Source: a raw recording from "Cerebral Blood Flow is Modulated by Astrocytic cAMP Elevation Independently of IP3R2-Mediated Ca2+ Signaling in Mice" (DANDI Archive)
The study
The authors ask whether raising cAMP in mouse cortical astrocytes, using the blue-light-activated adenylyl cyclase bPAC, changes vessel diameter, and whether this needs calcium release through the IP3 receptor type 2.

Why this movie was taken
It is one of many recordings and belongs to the control group compared with the bPAC mice; nobody selected it for what it shows. A female C57BL/6j mouse, 11 weeks old, under ketamine-xylazine, is filmed from above over somatosensory cortex with a one-photon macroscope (560 nm excitation). Left: fluorescence of a red astrocyte calcium indicator, brighter when calcium rises; vessels are dark and single cells are not resolved. Right: smoothed change from the first 14 s, mid-grey for none, white for +20%, black for -20%. A 25 ms blue pulse is expected at about 14 s, but its time is not stored or clearly visible in this file. The clip runs from 0 to 89.4 s in 150 frames, about 0.6 s apart, each averaging three raw frames; it is an excerpt of a longer recording. Scale not recorded. Motion and bleaching are uncorrected; blood volume, movement and bleaching also alter brightness.

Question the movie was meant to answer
In a control mouse, does the astrocyte calcium signal change after a brief blue-light pulse, and if so when, where and in which direction?

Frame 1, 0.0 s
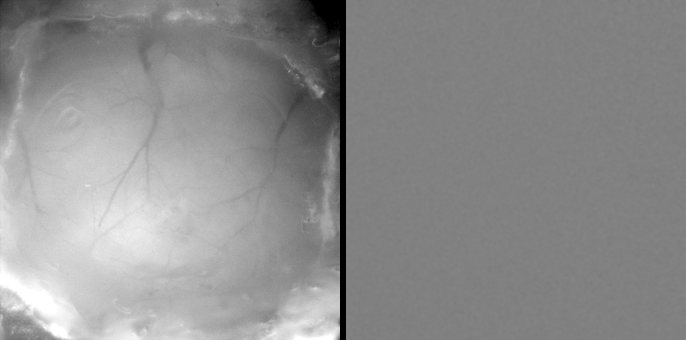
The astrocytes of this mouse's somatosensory cortex are near their own baseline: the change map is almost even across the window, with no patch of raised or lowered calcium. That map is referenced to the first 14 s, which include this frame, so it shows little early departure rather than an absolute calcium level.

Astrocytes tile the cortex and wrap vessels with their endfeet. In other work, their larger calcium rises come mostly from the endoplasmic reticulum through IP3 receptor type 2, often driven by noradrenaline, and ketamine-xylazine strongly suppresses spontaneous events. Here the indicator reports pooled calcium from many cells. Surface vessels branch across this tissue as dark lines because haemoglobin absorbs the excitation and emitted light, so a change in blood volume could also alter the signal. The brighter cortex toward one side of the window probably reflects uneven expression, illumination or optical access, not higher calcium.

In bPAC mice, blue light should make astrocytes produce cAMP. This control, presumably lacking the cyclase, tests whether the brief pulse, anaesthesia or the recording itself moves the signal. If light alone does nothing, the signal should show no time-locked change after about 14 s, apart from slow drift or spontaneous activity.

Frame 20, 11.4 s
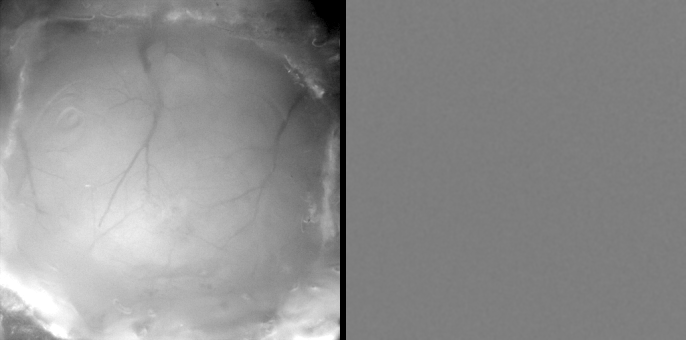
The astrocytes stay near resting calcium through these 11 s, all before the expected pulse. No patch, wave or vessel-following band of raised or lowered signal appears in the change map, and the surface vessels keep the same course and width. The pooled signal does slip by about half a percent, ending some 0.3% below reference, and the loss is already slightly larger over central cortex than at the margins. A dimming lamp should take nearly the same fraction everywhere, so it fits less well than slow bleaching; a little more absorbing blood or slightly lower calcium in many astrocytes cannot be excluded.

The quiet probably reflects the anaesthetic: general anaesthesia severely attenuates astrocyte calcium signals (PMC9352348), and in a separate awake recording of this same mouse the same signal swings spontaneously by roughly 20%. Small events in single cells or fine processes would still be averaged away here. The pre-pulse reference is therefore not flat but gently falling, and any later change must depart from that slope to count as a response.

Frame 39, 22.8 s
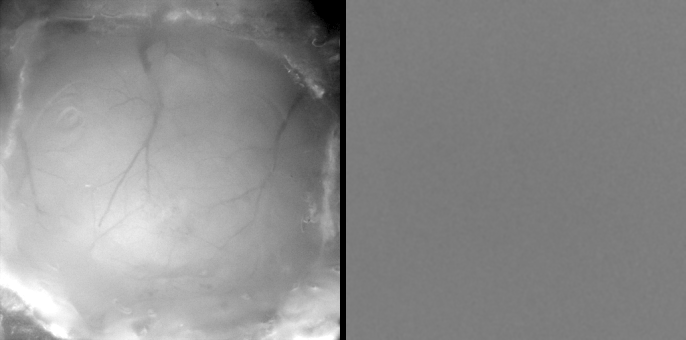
The astrocytes show no clear calcium response in the roughly 9 s after the expected pulse. The pooled signal lifts by only about 0.3-0.4% across the window from about 14 s and falls back at 19.8 s, with no patch, spreading wave or vessel-following band. By 22.8 s the central cortex lies about 0.7% below reference, several times the usual difference between neighbouring frames, which continues the slow loss seen before the pulse. The brief lift begins at about the expected pulse time, so a small effect of light cannot be ruled out, but this one trial cannot tell it from a spontaneous fluctuation in blood or calcium.

In a bPAC mouse given the same pulse under the same anaesthesia, the pooled signal starts up within about 3 s and reaches about 11% by 22.8 s, so a response of that kind would have been obvious. Blue light can directly and transiently brighten mApple-based red indicators without calcium (PMC4846379), and at sufficient energy it dilates arterioles in mice without light-sensitive proteins (PMC5290324). No flash-like brightening or visible dilation appears here. Because the pulse time is not stored, its delivery cannot be confirmed from this clip.

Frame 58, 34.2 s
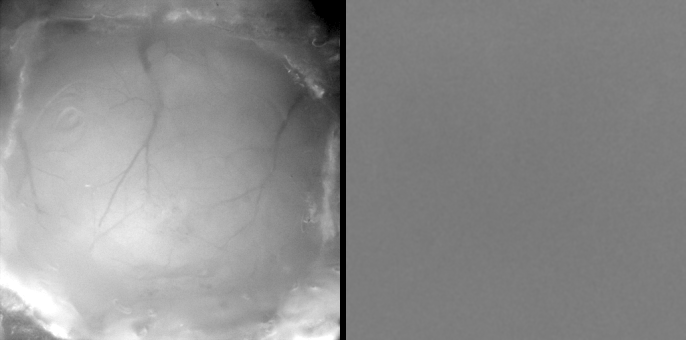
The astrocytes still show no clear calcium response about 20 s after the expected pulse. The change map holds no spreading wave or discrete patch, and the central cortex is only about 0.8% below reference, with less loss toward the margins, least near the root of the large central vessel. This shallow dip has deepened by about 0.1% since 22.8 s.

A broad, slow loss without an onset fits bleaching better than astrocytes actively lowering calcium, though the single signal cannot exclude a small calcium fall. A faint paler trace follows the central vessel, which has lost about 0.15% less than the cortex beside it. That is expected if part of the light over a vessel does not come from the indicator, because any loss of indicator signal is then diluted there; it need not mean endfoot calcium. Extra blood in that vessel should darken it rather than leave it paler, and it keeps its width.

The continued quiet makes a delayed, widespread release from the endoplasmic reticulum less likely over this period, but local events averaged out here remain possible.

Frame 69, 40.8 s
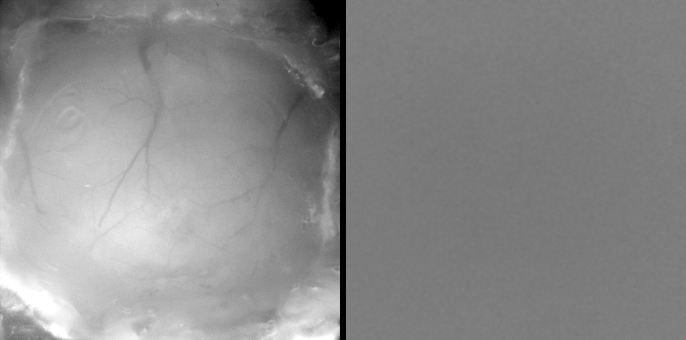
The astrocytes did not clearly change their pooled calcium between 34.2 and 40.8 s, about 20 to 27 s after the expected pulse. The central cortex stays about 1% below reference, apart from a paler excursion of about 0.35% at 36.6-37.2 s that covers the window without a focus and then subsides; no wave or patch emerges. The faint paler trace along the central vessel holds at about 0.15-0.2% through 37.8 s and is barely discernible by 40.8 s, which weakens any reading of it as sustained endfoot calcium. Vessel movement is not the cause, because the vessels stay in place to within a tiny fraction of their width; a small change in blood content could be.

The surface vessels keep their width, so the tissue gives no sign of a large vascular response either. The slow loss remains compatible with bleaching, blood absorption or a small calcium fall, but this stretch extends the period without a widespread calcium rise.

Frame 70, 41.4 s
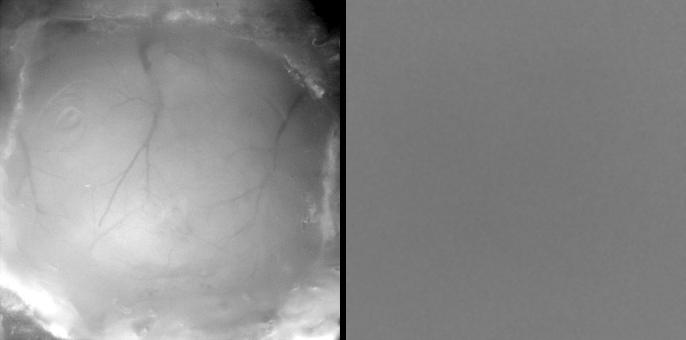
The astrocytes show no recognisable calcium event in this 0.6 s step, about 27 s after the expected pulse, although the pooled signal drops abruptly by about 0.4%, to 1.4% below reference over central cortex. That is nearly four times the usual difference between neighbouring frames, so it is probably a real fluctuation rather than noise. It has no focus or advancing edge, whereas astrocyte calcium released from internal stores usually rises over a second or more and, when it spreads, does so from cell to cell.

The drop is about twice as large over central cortex as at two of the margins. A lamp flicker should be more even, and the vessels do not move, so a passing change in blood content is a better candidate; a brief, shared dip in calcium is possible but nothing here identifies it. The surface vessels keep their course and width, and no new paler or darker band follows them, so neither endfoot calcium nor vessel calibre shows a detectable response.

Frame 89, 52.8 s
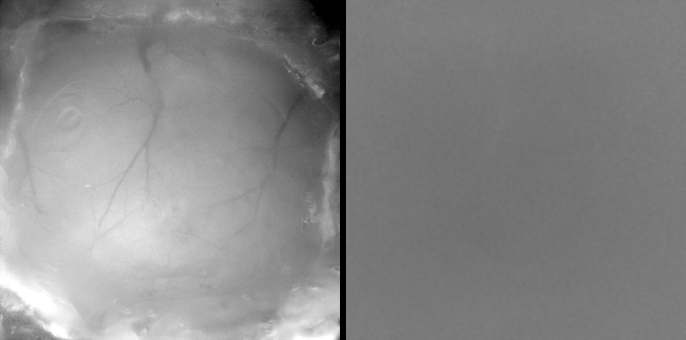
The astrocytes still show no clear calcium rise by 52.8 s, about 39 s after the expected pulse: no patch or wave forms at any point. The central cortex ends about 1.9% below reference, and some 0.5% of that is lost between 51.0 and 52.8 s, well beyond the usual frame-to-frame variation. The slow loss has therefore deepened, partly in a quick step. Bleaching can explain the slope but not a step this fast; a small rise in tissue blood or a shared dip in calcium could add it, and the signal does not say which. The step is larger over central cortex than at the margins, so a lamp change, which should be more even, fits less well.

The paler trace along the central vessel roughly doubles between 51.0 and 52.8 s, from about 0.12% to 0.24%, as the cortex around it dims. A vessel whose light comes less from the indicator would lose less in this way. The vessel does not move or measurably change width, and nothing identifies the trace as endfoot calcium.

The continuing quiet makes a delayed, widespread calcium rise after light alone still less likely, although local events would be averaged away.

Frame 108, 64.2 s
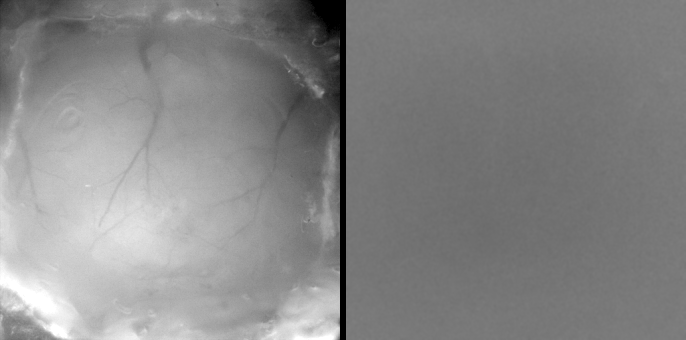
The astrocytes again show no clear calcium response, now about 50 s after the expected pulse. No patch or wave forms, and the central cortex has slipped to about 2.2% below reference, some 0.4% further since 52.8 s, at a steady pace with no onset.

The deficit remains broad, and the margins have lost only about a third to two thirds as much as the centre. In a separate awake recording of this mouse, large spontaneous swings of the signal are likewise weaker at the margins, in similar proportion. This suggests that less of the marginal light comes from responding indicator, so the same loss looks smaller there; uneven excitation could add to it. Bleaching would follow this pattern, but so would a small calcium fall, so the pattern does not settle the cause.

The faint trace along the central vessel weakens at about 59-60 s and is back by 64.2 s, while the vessel keeps its place and apparent width. This further weakens the case for sustained endfoot calcium; a passing change in blood content is a likelier cause of the wavering, on top of the vessel's smaller share of the loss.

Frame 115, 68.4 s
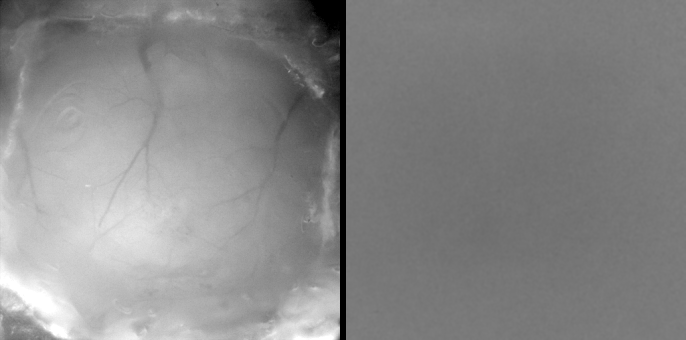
The astrocytes show no clear calcium event between 64.2 and 68.4 s, about 50 to 54 s after the expected pulse. The central cortex stays roughly 2-2.4% below reference, and no patch or wave forms. The map becomes paler by about 0.3% at 67.8 s and holds there at 68.4 s, a lift larger than the usual frame-to-frame variation but without a focus or edge, so it does not look like calcium spreading through astrocytes. Bleaching should not reverse under steady excitation, so such upward steps are probably blood-related or small shared calcium fluctuations on top of the slow loss. The lift is weaker at some margins, which fits a tissue change better than a lamp flicker.

The faint trace along the central vessel stays at about 0.15-0.2% through this interval, without a visible change in vessel width or position, so it does not follow the lift. The tissue therefore still gives no sign of a late, widespread response to light.

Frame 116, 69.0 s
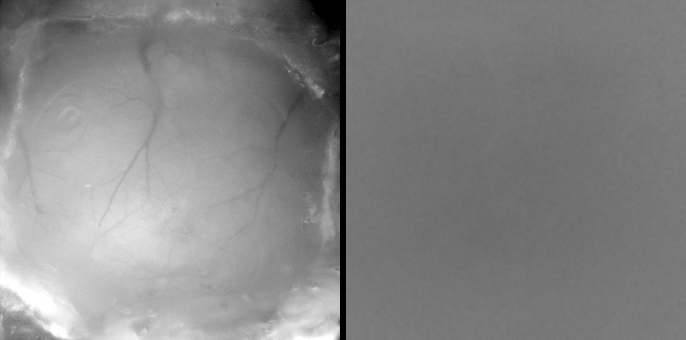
The astrocytes show no recognisable calcium event in this 0.6 s step, about 55 s after the expected pulse. The pooled signal drops by about 0.4% over central cortex, one of the larger steps between neighbouring frames so far, and this cancels the paler lift that began at 67.8 s, so together they form one brief excursion of about 1 s. A shift this broad and quick, with no focus or advancing edge, is more likely to come from a passing change in blood content, perhaps with breathing, than from release through IP3 receptors in many astrocytes at once. It is about half as large at some margins, so a lamp flicker fits less well, and a small shared calcium fluctuation remains possible.

The central cortex is now about 2.4% below reference, and the surface vessels keep their course and apparent width. The paler trace along the central vessel is still too faint to read as endfoot calcium. The tissue therefore adds no evidence of a late response to light, and the cause of the shallow deficit is still unresolved.

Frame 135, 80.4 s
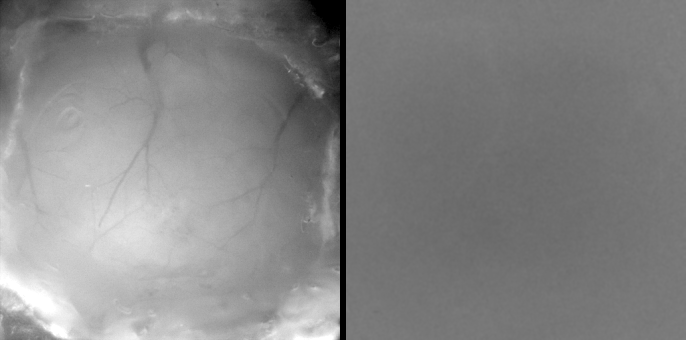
The astrocytes still show no clear calcium response by 80.4 s, about 66 s after the expected pulse. No patch, wave or new vessel-following band forms. The central cortex is now about 2.7% below reference, having lost a further 0.3-0.4% since 69.0 s.

The deficit has grown by about 0.8% since 52.8 s, close to the average pace of the whole recording so far, roughly 0.04% per second, with no onset or recovery. Bleaching of a small fraction of the indicator would look this nearly linear over such a short time, and a steadily rising tissue blood volume could mimic it. A slow fall in resting calcium, for example as anaesthetic depth drifts, also remains possible. The surface vessels keep their apparent width, but this does not rule out a blood-volume change in unresolved capillaries.

More than a minute without a widespread rise makes a slow, light-triggered response unlikely in this recording, if the pulse was delivered, though small local events would be averaged away.

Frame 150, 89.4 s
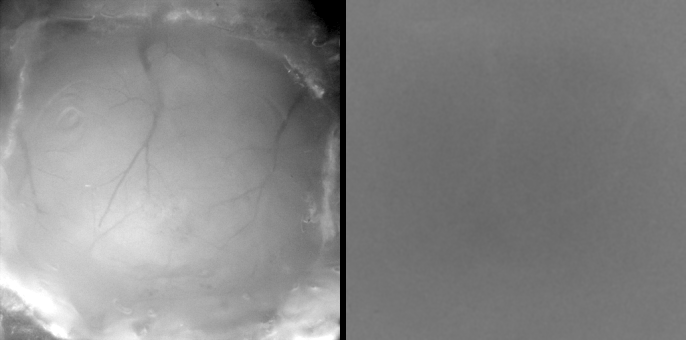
The astrocytes end the clip, about 75 s after the expected pulse, without a clear calcium response. No patch or wave forms, and the central cortex finishes about 2.9% below reference, some 0.2% lower than at 80.4 s, while the margins have lost much less.

At 89.4 s a faint paler trace follows the central vessel and, more weakly, the large vessel on the other side of the cortex. The central vessel now stands about 0.25% above the cortex beside it, after wavering but growing with the cortical loss. The simplest reading is that both vessels carry less indicator light and so lose less as the cortex dims. Endfoot calcium is possible but not needed, and blood content could explain the wavering; neither vessel moves, and the central vessel's width is unchanged to within about 2%.

For this control mouse, then, the pooled signal shows no clear, lasting rise after about 14 s, only a shallow, broad decline that began before the pulse and kept nearly the same slope. Bleaching probably contributes most, but a blood-volume change or a slight calcium fall cannot be excluded, nor can small local events or a response after the clip ends.

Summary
Cortical astrocytes tile the tissue and wrap vessels with endfeet. In other work, a main source of their calcium signals is release from the endoplasmic reticulum through IP3 receptor type 2 (PMC12293227), and anaesthesia severely attenuates these signals (PMC9352348). Here the indicator pools calcium from many astrocytes, while haemoglobin in vessels absorbs some of the light.

The astrocytes stayed near baseline, but the signal was already slipping before the expected pulse, to about 0.3% below reference at 11.4 s. A window-wide lift of about 0.3-0.4% ran from about 14 to 19 s; fluctuations of similar size recurred later, as at 36.6 and 67.8 s. No patch or wave followed. The central cortex then lost signal almost linearly, about 0.04% per second: 0.8% by 34.2 s, 1.9% by 52.8 s, 2.7% by 80.4 s and 2.9% by 89.4 s, and a third to two thirds of that at the margins. Small quick steps, such as those at 41.4 and 69.0 s, rode on this slope. A relatively paler trace along the vessels wavered but grew with the loss. The vessels did not move or measurably change width. Bleaching probably explains most of the decline, but more absorbing blood or slightly lower calcium could contribute.

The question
The movie answers in part. In this control mouse, the pooled astrocyte signal shows no clear, lasting change tied to the expected pulse. In a bPAC mouse given the same pulse under the same anaesthesia, the signal rose about 11% by 22.8 s; here it was 0.7% below reference at that time. The only lasting change is downward, broad and strongest centrally, and it began before the pulse. Three other anaesthetised control recordings, one from this mouse, end 3.0-3.3% below reference in the same way, so the drift is typical of these recordings. The small lift near 14 s is not repeated in those three, which makes a light effect unlikely but not impossible. Pulse delivery cannot be confirmed, events in single cells would be averaged away, and calcium cannot be separated from bleaching or blood volume.

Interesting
1. The vessels turn paler relative to cortex in proportion to the cortical loss, reaching about 0.25% at 89.4 s. In the bPAC mouse the vessels also change less than cortex, but upward, when calcium rises. Vessel areas therefore probably carry less indicator light, and endfoot calcium is not needed. Confidence is moderate. Two-photon imaging of endfeet with labelled plasma would test it.

2. The loss is weaker at the margins, and so are the large spontaneous swings in an awake recording of this mouse. The margins probably contain less responding indicator, although uneven excitation may add to it. Confidence in the pattern is high, in its cause moderate. A calcium-insensitive red protein and no-pulse recordings at several excitation powers would separate these.

3. Quick steps of 0.3-0.5%, as at 19.8, 41.4 and 69.0 s, are larger over central cortex than at some margins, unlike an even lamp change. They may be blood fluctuations or small shared calcium changes; fast, synchronised astrocyte calcium oscillations have been reported in rats under ketamine-xylazine (PMC11354863). Confidence in the cause is low. Faster imaging with haemoglobin reflectance and respiration records would distinguish them.

